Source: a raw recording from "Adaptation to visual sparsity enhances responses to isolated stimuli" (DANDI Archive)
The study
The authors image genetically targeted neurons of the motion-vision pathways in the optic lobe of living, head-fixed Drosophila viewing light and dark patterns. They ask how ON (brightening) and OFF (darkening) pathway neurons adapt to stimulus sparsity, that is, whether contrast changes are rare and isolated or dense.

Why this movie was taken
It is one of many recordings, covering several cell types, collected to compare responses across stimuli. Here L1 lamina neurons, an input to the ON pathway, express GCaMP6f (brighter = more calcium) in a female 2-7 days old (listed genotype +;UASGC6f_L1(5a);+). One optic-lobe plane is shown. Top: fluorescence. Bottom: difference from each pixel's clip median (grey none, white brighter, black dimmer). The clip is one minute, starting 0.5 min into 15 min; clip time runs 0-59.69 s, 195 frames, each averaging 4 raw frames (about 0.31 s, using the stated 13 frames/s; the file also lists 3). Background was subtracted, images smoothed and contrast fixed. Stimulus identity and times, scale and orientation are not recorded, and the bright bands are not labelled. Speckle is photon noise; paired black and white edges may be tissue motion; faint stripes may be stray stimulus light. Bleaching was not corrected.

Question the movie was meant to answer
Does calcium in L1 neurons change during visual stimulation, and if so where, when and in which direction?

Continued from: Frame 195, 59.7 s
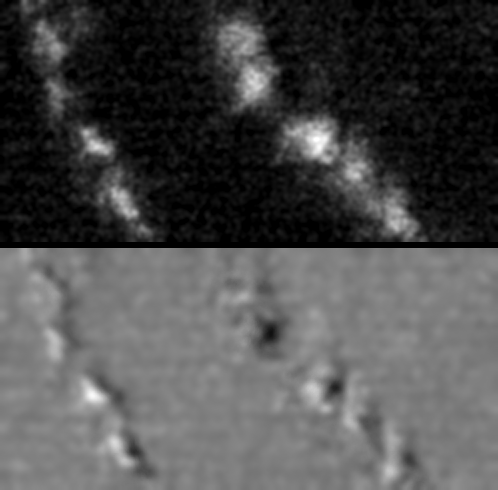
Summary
Photoreceptor histamine inhibits L1, so darkening should depolarize its terminals and raise calcium, while brightening should lower it. L1 releases glutamate, which inhibits its ON-pathway targets and so inverts the sign. The two bands are probably M1 and M5 terminals, though which is which is unknown.

L1 calcium in the weaker tier changes in two ways. From 29.2 to 31.7 s the whole visible tier rises, to about 45% and then near 35%, while background grain drops by a third, as if the display went dark. When the grain returns, the tier falls below its median by 32.3 s. Six brief surges, of about 50-120% per swelling, occur near 10.8, 18.5, 27, 38, 50.5 and 58.3 s. Most travel along the tier within 0.3-0.6 s: toward the faint process near 10.8, 18.5, 50.5 and 58.3 s, and away from it near 27 and 38 s. Part of the stronger tier gains 8-18% before the first kind and after the second. Otherwise the tissue mainly rocks sideways, no more during surges than between them.

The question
Yes, very probably. Calcium rises in L1 terminals, mainly in the weaker tier, during a probable dark interval, and falls when light returns. This agrees with L1's known transient and sustained responses to darkening (PMC8967382). The brief surges are probably dark edges or bars passing over successive columns. In another L1 fly of this dataset, similar brief surges occur, and gains of this size vanish within one or two frames when the display lights up, so the speed does not argue against calcium. Tissue beyond the stronger tier also brightens with each surge, so some tilt through focus cannot be excluded. Stimulus identity and times are not recorded, so adaptation to sparsity cannot be judged.

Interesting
1. The surges run in two mirrored orders. Opposite directions of one moving stimulus would explain this; opposite tilts could mimic it. I am fairly confident of the order, less of the cause. Receptive-field mapping and a calcium-insensitive red marker would separate them.

2. The weaker tier responds far more: about 35% in the probable dark interval against about 3% in the stronger tier. Two other L1 flies show a similar imbalance, roughly 40-65% against 10-16%, so it is probably not one fly's tilt. Layer-specific inputs, calcium handling or a higher resting signal could cause it. Sparse labelling of single L1 cells, with both arbors imaged during full-field flashes, would test this.

3. Several surges are followed within about a second by a smaller rise of about 20%, and so is the return of light at 32 s. L1 may rebound after light-driven hyperpolarization, or the stimulus may contain a second dark feature. My confidence is low; voltage imaging during timed edges would decide.

